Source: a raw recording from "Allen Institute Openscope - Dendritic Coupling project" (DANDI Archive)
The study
Awake, head-fixed mice, free to run on a wheel, watch Gabor-patch sequences or natural movies, first habitual and in later sessions with pattern violations. The collection was made to ask whether coupling between apical dendrites and cell bodies depends on how well visual input matches predictions.

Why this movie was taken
It is one excerpt of many recordings, not chosen for its content. Male mouse 656228 (Cux2-CreERT2;Camk2a-tTA;Ai93, 102 days old), primary visual cortex; GCaMP6f in layer 2/3 pyramidal neurons brightens as calcium rises with activity. Two planes were recorded simultaneously by two-photon: left, nominal 36 µm, aimed at apical dendrites (may include upper somata); right, 148 µm, aimed at cell bodies. A bright cell can ghost at the same spot in the other panel. Motion-corrected and denoised by the authors; 9.5 Hz, 3 raw frames averaged per frame (about 0.3 s); fixed contrast, set separately per panel; scale not recorded. Stimuli: 'worms' forward 0.7-9.7 s; 'worms' reversed then forward 10.7-19.7 s; 'flower' reversed 20.7-29.7 s; 'Touch of Evil' forward 30.7-39.7 s, reversed 40.7-49.7 s; 1 s blanks between. Running (2.5 s means) 0-8 cm/s, highest about 10-17.5 s.

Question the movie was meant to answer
Which structures in each plane change brightness, when, and is there any relation between planes, to the movies or to running?

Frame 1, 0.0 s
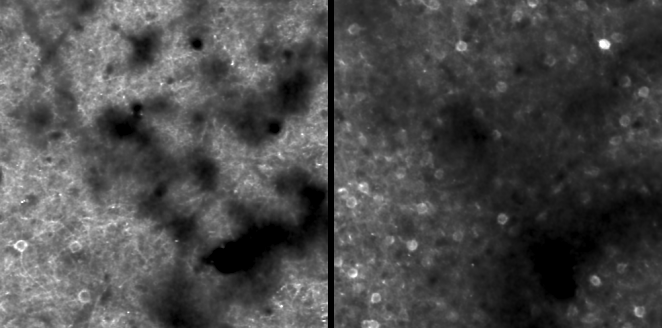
Layer 2/3 pyramidal neurons in primary visual cortex take feedforward input mainly on basal and proximal dendrites, while their apical tufts in layer 1 receive much of the feedback carrying context and, perhaps, expectation. Somatic spikes can travel back into the tuft, and tuft depolarisation can promote firing, so the two compartments may be coupled or act apart. GCaMP6f reports the calcium from both, rising within tens to hundreds of milliseconds and decaying more slowly, so this film shows bursts of activity rather than single spikes. The movies and the animal's running now test what drives each level.

At this moment, in the blank before the first clip, the shallow plane is a dense felt of fine processes with small bright puncta, and a few ring-shaped somata lie among them, either superficial cells or ghosts from below. The deeper plane holds scattered somata, mostly dim rings because the indicator is excluded from the nucleus. One soma is far brighter and evenly filled, with stubs of proximal dendrite; it is either firing strongly or overloaded with indicator, and only its later changes can tell. The dark branching gaps are probably blood vessels and their shadows, so silence there means little. A single frame sets only a baseline.

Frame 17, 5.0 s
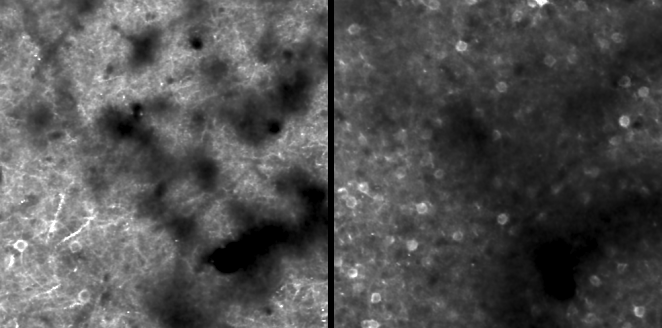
Activity here is sparse: single layer 2/3 neurons fire in separate bursts rather than the population responding to 'worms' together. The brilliant soma at the start was firing, not overloaded, because it fades to a dim ring by about 1.6 s. A short shallow process a few soma widths from its matching position dims with it, probably one of its own dendrites clearing calcium faster. A second deep soma is bright by 0.6-0.9 s, as the clip begins, dips at 1.3 s, then rises again and stays high to about 3.2 s. The dip shows at least two bursts. One episode cannot show that the clip drove it, and the faint blob at its matching spot in the shallow plane is probably a ghost.

From 4.7 s several beaded, probably spiny shallow dendritic segments light up together, peaking at 5.0 s, and an elongated, ringless superficial structure at the field's edge rises with them. They are probably branches of one tuft, filled by back-propagating spikes or a dendritic spike, and the edge structure may be its trunk or a clipped soma. No deep soma beneath brightens to match. A deep soma at the far edge flares in the same two frames, but it lies many soma widths away, so shared input explains it better than parentage.

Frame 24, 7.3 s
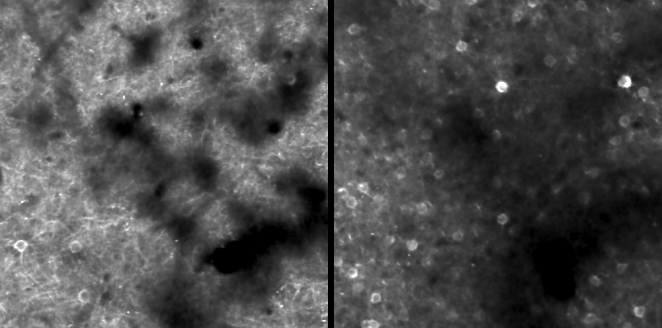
The tuft event was brief: its shallow branches are much dimmer by 5.4 s and back in the background by 5.7 s. That suggests one short burst of calcium entry without sustained input, and thin dendrites, with their high surface-to-volume ratio, generally clear calcium fast. The edge soma that flared at 5.0 s fades over much the same interval, so a link remains possible but untested.

After a lull of about a second, two widely separated deep neurons go from dim rings to brightly filled somata between 6.9 and 7.3 s, probably each firing a burst. Their neighbours stay near baseline, so a subset is recruited, not the local population. They may share tuning to a feature in 'worms', or coincide by chance; a repeat of the forward clip could help decide. No extended shallow branch lights with them. The faint ring at one cell's matching shallow position is probably a ghost, and their tufts may lie outside that plane.

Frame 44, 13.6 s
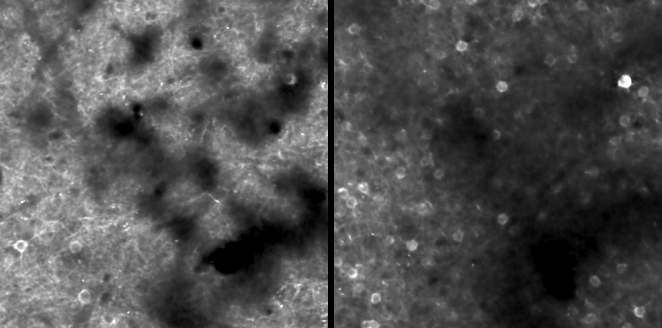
The same two deep neurons fire again, and the partner's calcium rises with a shallow structure that could be its dendrite. The more central cell is dim by 8.2 s, while its partner grows brighter, stays raised at 9.5 s and reaches a dim ring by the 10.4 s blank; it probably kept firing longer. Both are quiet at 11.3 s, early in the second 'worms' clip. By 12.6-12.9 s both are bright again, the central cell leading; by 13.6 s it is fading and the partner is brilliant. This overlap with different durations suggests a shared trigger acting on cells with their own firing.

In the shallow plane, a compact process about three soma widths from the partner's matching position is bright from 12.9 to 13.6 s and was weakly raised at 8.2 s, so it twice follows this cell. The ring directly above the partner is probably a ghost. Elsewhere, scattered short segments flare near 12.0 s without a bright deep soma, and a bent segment lights at 13.6 s although it was dark during the partner's 8.2 s peak.

Running is increasing, and the diffuse neuropil signal in both planes rises slightly from 11.7 to 13.2 s, so a weak state change shared by many processes is possible. Most somata still hold steady.

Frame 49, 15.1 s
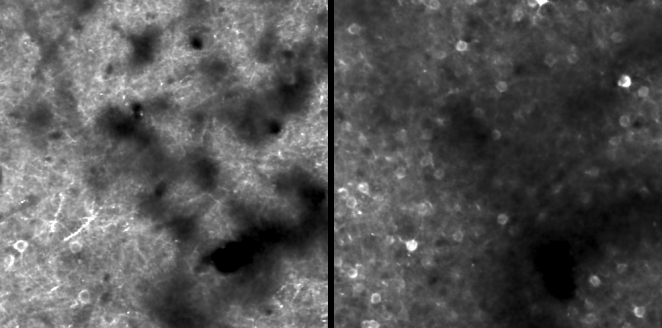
The tuft that flared at 5.0 s becomes active again, now as part of a wider event. The same two spiny shallow segments light up at 14.8 s and are brighter and longer at 15.1 s, with the same short third piece nearer the plane's edge. The elongated superficial edge structure rises with them again, beside its steadily bright ringed neighbour, so it is the best candidate for their trunk or parent. In the deep plane, the far-edge soma that flared at 5.0 s is clearly up at 14.8 s, and one nearly beneath the segments fills only at 15.1 s.

That last cell is a plausible parent by position, but it was silent when these branches flared at 5.0 s, and its lag gives no support. The far-edge soma has matched twice, but it lies too many soma widths away for a compact layer 2/3 tuft, so it probably shares input with the tuft's owner.

The bent segment from 13.6 s fades by 14.2 s. The earlier brilliant deep neuron dims until 14.8 s, then rises again, suggesting renewed firing. The diffuse neuropil signal also climbs across both planes from 14.8 to 15.1 s, during running, so a shared drive has begun to act on many processes, though only a subset of somata fill.

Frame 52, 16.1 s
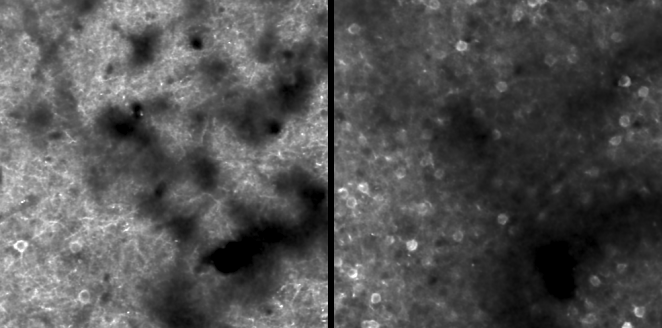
The burst spreads into a brief, field-wide rise in calcium before it ends. The diffuse neuropil signal of both planes peaks together at about 15.4-15.8 s and is much lower by 16.1 s, while the animal runs. In layer 2/3 of V1, neuropil fluctuations not locked to the stimulus are coherent over at least 200 µm and depend on brain state (PMC5519560), so arousal or running may contribute, as could the clip.

Inside that rise, the thin branches clear first. Both main shallow segments dim sharply by 15.4 s and are nearly lost by 15.8 s, and the superficial edge structure fades with them. The deep soma beneath dims more slowly and is still somewhat raised at 16.1 s; its larger volume or a few extra spikes could explain this, so the decays do not identify the parent.

Activity also passes to other cells. The brilliant deep neuron returns to a dim ring, while another brightens from 15.4 s and peaks around 15.8 s, as does a deep soma at the field's edge. At 15.4 s short shallow processes a few soma widths from the first of these flare and then fade; one coincidence inside a general rise cannot establish a link. A shared drive and selective somatic bursts therefore occur together.

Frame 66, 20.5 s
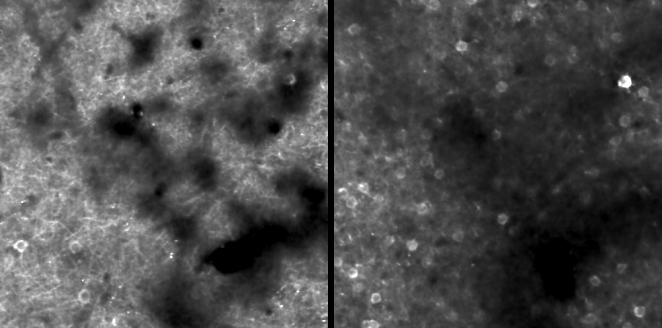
One deep layer 2/3 neuron fires strongly as the second 'worms' clip ends and stays active into the blank. It is the partner cell of the earlier pair: it sinks from a fading ring at 16.1 s to a very dim one by 18.3 to 18.9 s. It is already bright in the frame starting at 19.5 s, which straddles the 19.7 s offset, and is brilliant from 19.9 to 20.5 s. Late content or spontaneous firing is therefore at least as likely a trigger as the offset. The persistence suggests repeated spikes, though GCaMP6f decay contributes. The ring at its matching shallow position is probably a ghost. The compact shallow process about three soma widths away, which rose with this cell near 13 s, rises with it again at 19.5 s; this repeat makes it a plausible dendrite of this neuron.

Before that, a short forked shallow dendrite flares at 16.7-17.0 s and is nearly gone by 17.7 s, with no clear deep somatic partner. Another deep soma brightens briefly at 18.3 s while short shallow processes some distance away flare; one coincidence cannot link them. A short row of shallow puncta, perhaps spines or dendritic swellings, stands out by 20.5 s. Many dendritic and somatic events still occur apart.

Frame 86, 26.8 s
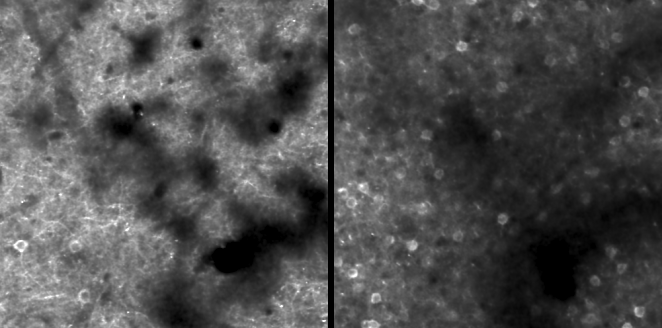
The deep neuron that fired around the end of 'worms' shuts down early in reversed 'flower'. It is still brilliant at 21.4 s, 0.7 s after onset, but by 22.7 s its darker nucleus shows again, and it nears baseline by about 24 s. A fall over one to two seconds fits tapering spikes plus indicator decay. Because its activity spans the blank and the new onset, neither one simply switches it on or off. Its matching shallow ring fades too, fitting a ghost, and the nearby shallow process that follows this cell drops from 21.7 s, before the soma, as a thin dendrite should.

At 21.4 s several thin shallow dendrites flare, including a long branch well away from the rest, while the deep soma that was active early in the film fills almost beneath one group. It is down by 22.4 s. Shared input or parentage could explain that overlap. Two deep somata at the field's edge then flare briefly at 22.7 s.

Between 25.8 and 26.5 s short shallow segments stand out, fading by 26.8 s, yet the soma beneath stays dim. Edge somata in the deep plane are bright over that interval, but far away. The segments may carry local dendritic calcium, or belong to a cell outside both planes.

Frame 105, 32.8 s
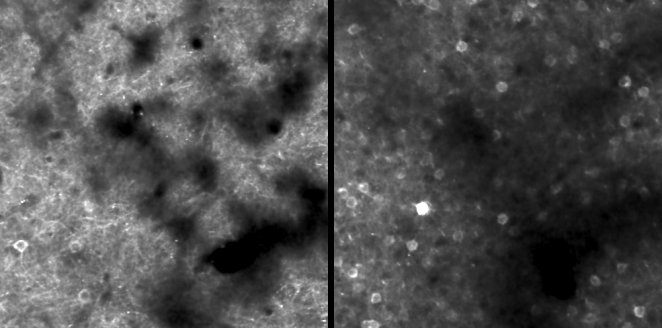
Upper dendrites are active first, then single deep neurons, one of them with a shallow partner. Late in reversed 'flower', short segments brighten at 27.7 s, and by 28.7 s several flare across widely separated parts of the shallow plane, then are lost by 29.6 s. Their spread suggests several cells sharing input. No deep soma fills beneath them, though one at the field's edge bursts at 28.1-28.4 s and is fading by 28.7 s.

A deep neuron is bright from 29.0 s and brilliant by 29.6 s, before the clip ends, so the offset cannot have triggered it. It is the cell that was firing at 0.0 s. The shallow process that faded with it then rises with it now, peaking at 29.6-30.3 s and dimming first. That process lies a few soma widths from the matching position, with no deep structure beneath to cast a ghost, so it is probably this neuron's dendrite. The soma is fading at 31.8 s and a ring by 32.8 s, spanning the blank and the start of 'Touch of Evil'.

As it fades, a distant deep neuron rises at 31.8 s and is fully filled by 32.8 s, about 2 s into the clip. Clip content could drive this, but one event cannot show it. The faint blob at its matching shallow position is probably a ghost.

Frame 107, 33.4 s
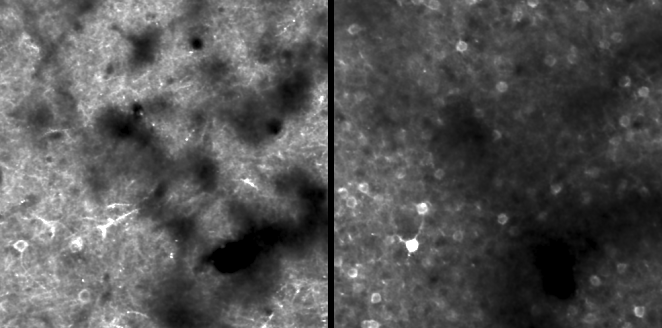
One deep layer 2/3 neuron fires a strong burst within an event that sweeps both layers. By 33.1 s, about 2.4 s into 'Touch of Evil', it goes from a dim ring to a filled soma and two of its processes light up. Calcium therefore rises in its dendrites as well as the cell body, probably through back-propagating spikes. One process reaches toward the neighbour that was already brilliant, but it stayed dark while only that neighbour was bright, so it probably belongs to the newly active cell.

In the same frame shallow branches, one thick and forked, flare on both sides of its matching position and strengthen by 33.4 s, as a spreading tuft might. Their connection is not visible and their order is unresolved. At least six other branches flare too, some on the far side of the field, so several cells must be involved. One segment beside the fork also flared at 28.7 s, when this soma was silent. The diffuse neuropil signal of both planes peaks at 33.4 s, in a period when the animal is running again. A drive shared by many neurons is therefore at least as likely as soma-to-tuft coupling in one.

The shallow ring above the soma may be a ghost. The earlier neuron holds through 33.1 s, then falls back to a bright ring.

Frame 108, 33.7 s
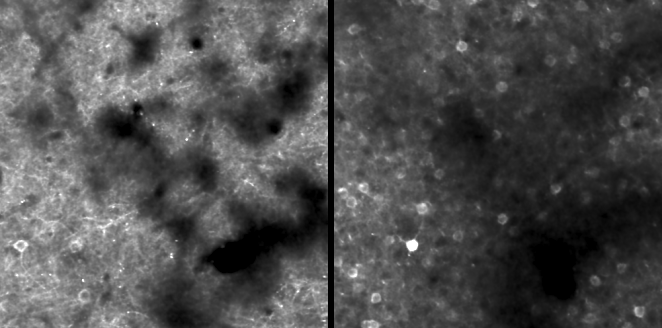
The upper dendrites clear their calcium while the deep soma still holds its own, which ends the fast phase of this event. Within 0.3 s the shallow branches on both sides of the soma's position drop together, the thicker forked segment remaining as a thin trace. The soma's own processes in the deep plane dim too, although its body stays filled. Thin dendrites losing calcium faster than a large soma would explain this without any further spikes, but continued somatic firing that no longer strongly invades the tuft is also possible.

The shared fall fits branches of one tuft, but it does not prove it. The distant shallow branches, which are too widely spread to belong to this cell, fade at the same time, and the diffuse neuropil signal of both planes returns nearly to its level before the event. A brief common input that ends for many neurons at once would look the same.

The shallow ring above the soma also dims. If it is a ghost, the soma is probably already declining, hidden because its brightness saturates the display. The earlier neuron's ring weakens further, and most other somata stay steady as the clip continues.

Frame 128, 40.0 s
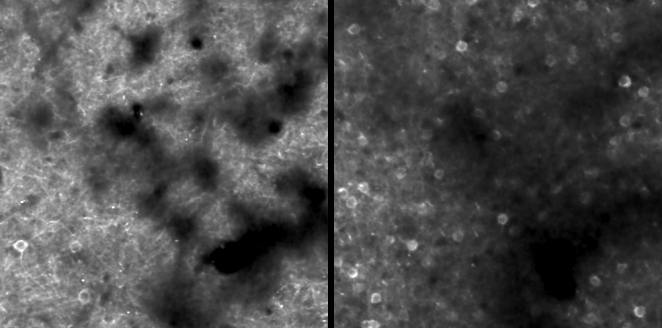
The deep neuron that burst at 33.1 s stops firing, and a tuft that flared earlier fires again while the deep somata are silent. By 34.7 s the soma is back to a modest ring and the forked shallow segment above is nearly gone. That is fast enough for ordinary indicator decay after a short burst, so the prolonged somatic firing I left open now looks less likely.

At 35.0-35.3 s the beaded shallow branches seen at 5.0 and 15.1 s light up together again, with the elongated edge structure that rose with them both times. The soma beneath has just fallen quiet and no other deep soma fills, not even the far-edge one that accompanied the earlier flares. The branches and edge structure therefore probably form one cell, with its soma outside the deep plane. In layer 5 of V1 nearly all tuft events also reach the soma (PMC6974354), so a somatic burst out of view is plausible.

Deep somata then stay quiet for over two seconds as 'Touch of Evil' runs on. The former partner cell is a dim ring at 37.8 s, brilliant by 38.5-39.1 s and a fading ring by 40.0 s. It fired before the clip ended, so the offset was not its trigger. The compact shallow process that follows this cell rises again at 38.8-39.1 s, strengthening the case that it is its dendrite; the ring directly above is probably a ghost.

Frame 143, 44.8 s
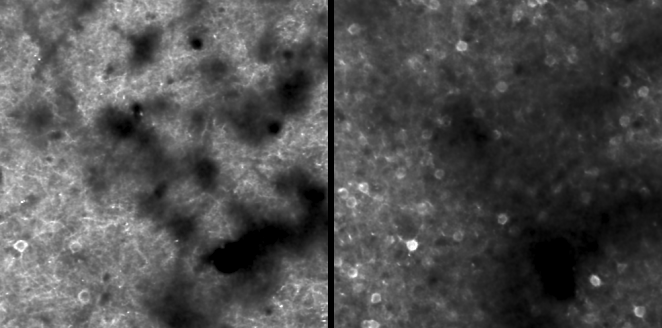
Layer 2/3 stays mostly quiet across the blank and the first seconds of reversed 'Touch of Evil', so clip onset evokes no visible population response. The neuron that fired late in the forward clip declines to a dim ring by about 41 s, as expected of indicator decay without much new firing. One small deep soma is raised from 42.6 to 43.5 s and back at baseline by 44.1 s, probably a brief burst.

Two widely separated deep neurons then fill between 44.1 and 44.8 s, and a third at the far edge starts to rise. The brilliant one is the cell that burst at 15.1 and 33.1 s. Shared tuning, shared state or chance could explain the pairing; the animal has begun running again after a still period. If the clip is simply played backwards, the same images passed near 35.6 s, when deep somata were silent, so image content alone is a poor trigger; reversed motion or order, or spontaneous firing, remains possible.

No extended shallow branch flares strongly with them, although the brilliant soma is again close to filling the display range. The forked branches that accompanied it at 33.4 s stay near background, so either its spikes do not always invade them or they belong to another cell. The short bent segment of 13.6 s lights again at 43.8 s, once more without a deep partner.

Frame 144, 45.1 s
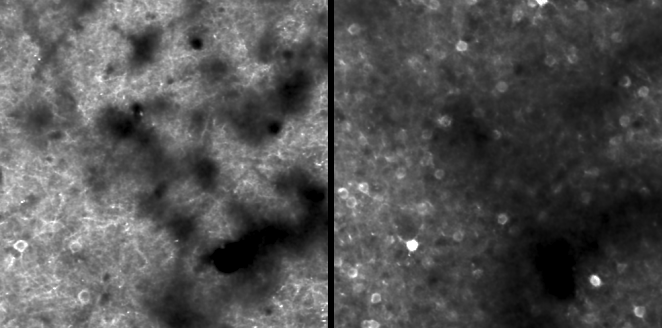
More layer 2/3 neurons join the activity within about 0.3 s, some 4.4 s into the reversed clip, so this is no longer just a pair of deep cells. The brilliant one fills further and shows short proximal stubs, suggesting continued spiking, and its distant partner roughly doubles its rise. The deep soma at the plane's far edge jumps from modest to brilliant, and another, well away, appears as a clearer ring. The diffuse neuropil signal of both planes climbs at the same time, during running. Only a scattered subset of somata fills, but the surrounding processes brighten broadly, which points to input or state shared across the field rather than chance alone.

In the shallow plane, the elongated edge structure brightens again beside its steady ringed neighbour, and its beaded branches become faintly clearer. The far-edge deep soma also accompanied this tuft at 5.0 and 15.1 s, but not at 35.0 s, so the two probably share some input without being one cell. A short segment also lights at the opposite edge. The forked branches above the brilliant soma rise only slightly, although it looks as bright as before, so its tie to them remains weak.

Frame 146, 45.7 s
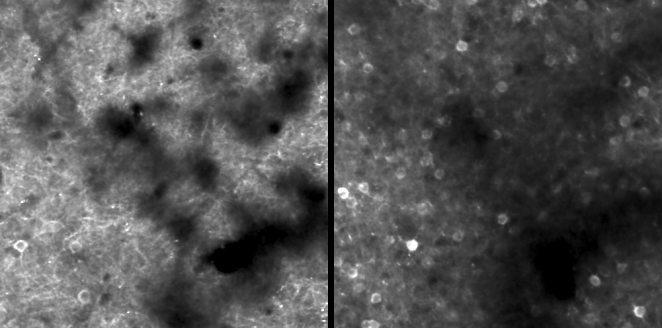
The shared rise peaks and the active set turns over within 0.6 s, so staggered short bursts sit on a common swell. The diffuse neuropil signal of both planes is highest at 45.4 s and lower by 45.7 s, as near 15.4 and 33.4 s, each time during a running period. The distant partner falls from filled to a ring; the far-edge deep soma holds most of its signal at 45.4 s but only about a third at 45.7 s, fitting brief bursts followed by indicator decay. The brilliant central cell dips slightly, then recovers by 45.7 s, so it probably spiked again. At 45.4 s a deep soma at another edge jumps from a ring to brilliant and holds, its nucleus still partly dark, and other previously dim cells appear as modest rings.

In the shallow plane, a short process with bright swellings flares at 45.4 s and keeps more than half of its signal at 45.7 s. It also flared at 15.4 and 33.4 s, so it follows these shared events. The brilliant central cell was active each time too, but lies almost a field's width away, and the newly brilliant edge soma is just as far. Neither is a plausible parent, so common input is the better explanation.

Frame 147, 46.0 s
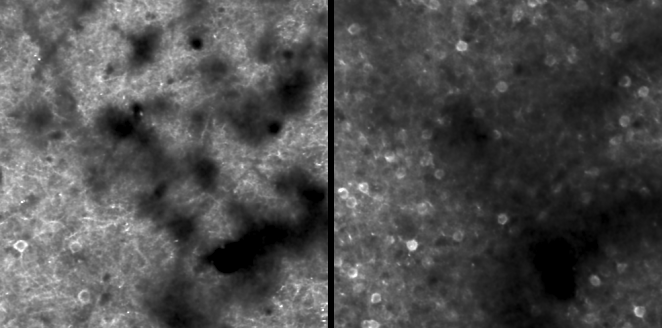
The recruited cells are now shutting down, and decay dominates this interval. The edge neuron that became brilliant at 45.4 s drops from near saturation to an uneven ring by 46.0 s, its nucleus dark again. A fall this quick fits a brief burst followed by ordinary GCaMP6f decay, with little further spiking. The brilliant central cell, which I thought was probably still spiking at 45.7 s, also dims, though it stays filled; its firing has probably tapered, but saturation may have hidden an earlier start to that decline.

One small deep neuron goes the other way, its cytoplasm brightening mostly on one side, probably because the optical section cuts it off-centre. It is a modest, single-cell rise; neighbours stay level.

In the shallow plane, the short bright process loses its remaining signal and no branch flares above the newly rising cell. The superficial ringed soma holds steady. Nothing here shows coupling between layers.

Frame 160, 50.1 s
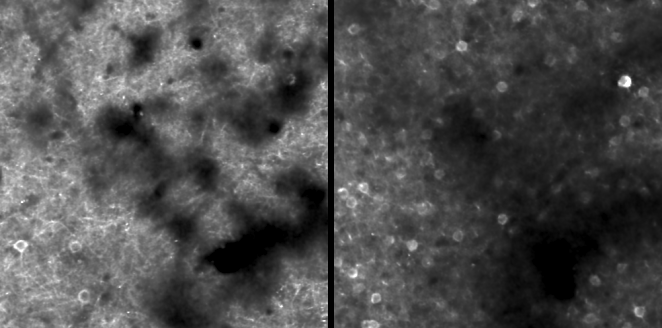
Sparse, staggered firing continues to the end of reversed 'Touch of Evil', and an old pair of neurons fires together once more. The small deep neuron that had begun rising at 46.0 s is brilliant at 46.3-46.6 s and near baseline by 47.3 s. My "modest rise" was the start of a short, strong burst. The central cell sinks toward a ring, as GCaMP6f decay would predict.

After a lull, two separated deep neurons are bright by 48.9 s, before the clip ends, so its offset did not trigger them. They are the pair that fired together at 7.3 and near 13 s. As before, the more central one is back to a ring within about a second, while the other brightens further and stays filled 0.4 s into the blank, so it probably kept spiking. Their repeated joint onset, now in a different clip, suggests shared input; their different durations point to cell-specific activity.

A shallow ring appears at the longer-firing cell's matching position, in dark, probably vessel-shadowed tissue, and is likely a ghost. The compact shallow process about three soma widths away rises with this soma yet again, from 48.9 s. No continuous dendrite joins them, but a match at burst after burst makes soma-dendrite coupling in this cell the film's best-supported relation between planes.

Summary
Layer 2/3 pyramidal neurons combine input to their cell bodies and basal dendrites with feedback reaching their apical tufts. GCaMP6f reports calcium from both. For most of the film activity was sparse: single deep neurons changed from dim rings to filled somata and returned within one to a few seconds, while most neighbours stayed level. One cell fired at 0.0 and 29-31.8 s; another in five episodes (7.2-10, 12.6-16, 19.5-23, 38.5-40 and 48.9 s onward). Against this, three shared events stood out, at about 15.4, 33.4 and 45.4 s: several somata burst, shallow branches flared, and the diffuse neuropil signal rose across nearly the whole of both planes for about a second. Upper dendrites also flared alone, notably at 12.0, 28.7 and 35.0 s. Thin branches usually lost signal before somata, as expected from their high surface-to-volume ratio.

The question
The movie answers this partly. What changes is clear: individual deep somata, short or branching shallow dendrites, and the diffuse neuropil of both planes. Between planes, two deep somata have a shallow process a few soma widths from their matching position that rises with them repeatedly: weakly at 8.2 s, then clearly near 13, 19.5, 39 and 49 s for one, and at 0.0 and 29.6 s for the other. These are the best candidates for soma-dendrite coupling, though no continuous dendrite is visible. The shallow branches at 33.1-33.4 s are weaker evidence, because distant branches and neuropil rose too. Rings or blobs directly above bright somata are probably ghosts. Bursts occurred in every clip and across blanks, with no population response locked to onset or offset. All three shared events fell in running periods, but other running brought none, so running or arousal may contribute without being shown as the cause. One pass cannot separate this from clip content.

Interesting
First, the same beaded shallow branches and an elongated edge structure flared together at 5.0, 15.1 and 35.0 s, and faintly at 45.1 s. The deep soma beneath was silent at 5.0 s and already quiet by 35.0 s, so it is probably not their parent. One cell with its soma outside the deep plane is likely. Recurrence: confident; parentage: moderate. Tracing a volume stack would test it.

Second, that deep soma filled to a similar displayed brightness at 33.4 and 44.8-45.1 s, yet the forked branches near it flared strongly only at 33.4 s. Either its spikes invade the tuft only sometimes, as about 40% of somatic events fail to reach the tuft in layer 5 (PMC6974354), or the fork belongs to another cell. Display saturation could also hide a stronger burst at 33.4 s. Confidence: low. Stimulating that soma alone while imaging the branches would decide.

Third, two separated deep neurons began bursts together near 7.3, 12.6 and 48.9 s, in different clips, although one of them also fired without the other. Shared input is likely; its source is unknown. Recurrence: fairly sure. Many repeats, grey-screen periods and pupil tracking would separate visual drive from state.

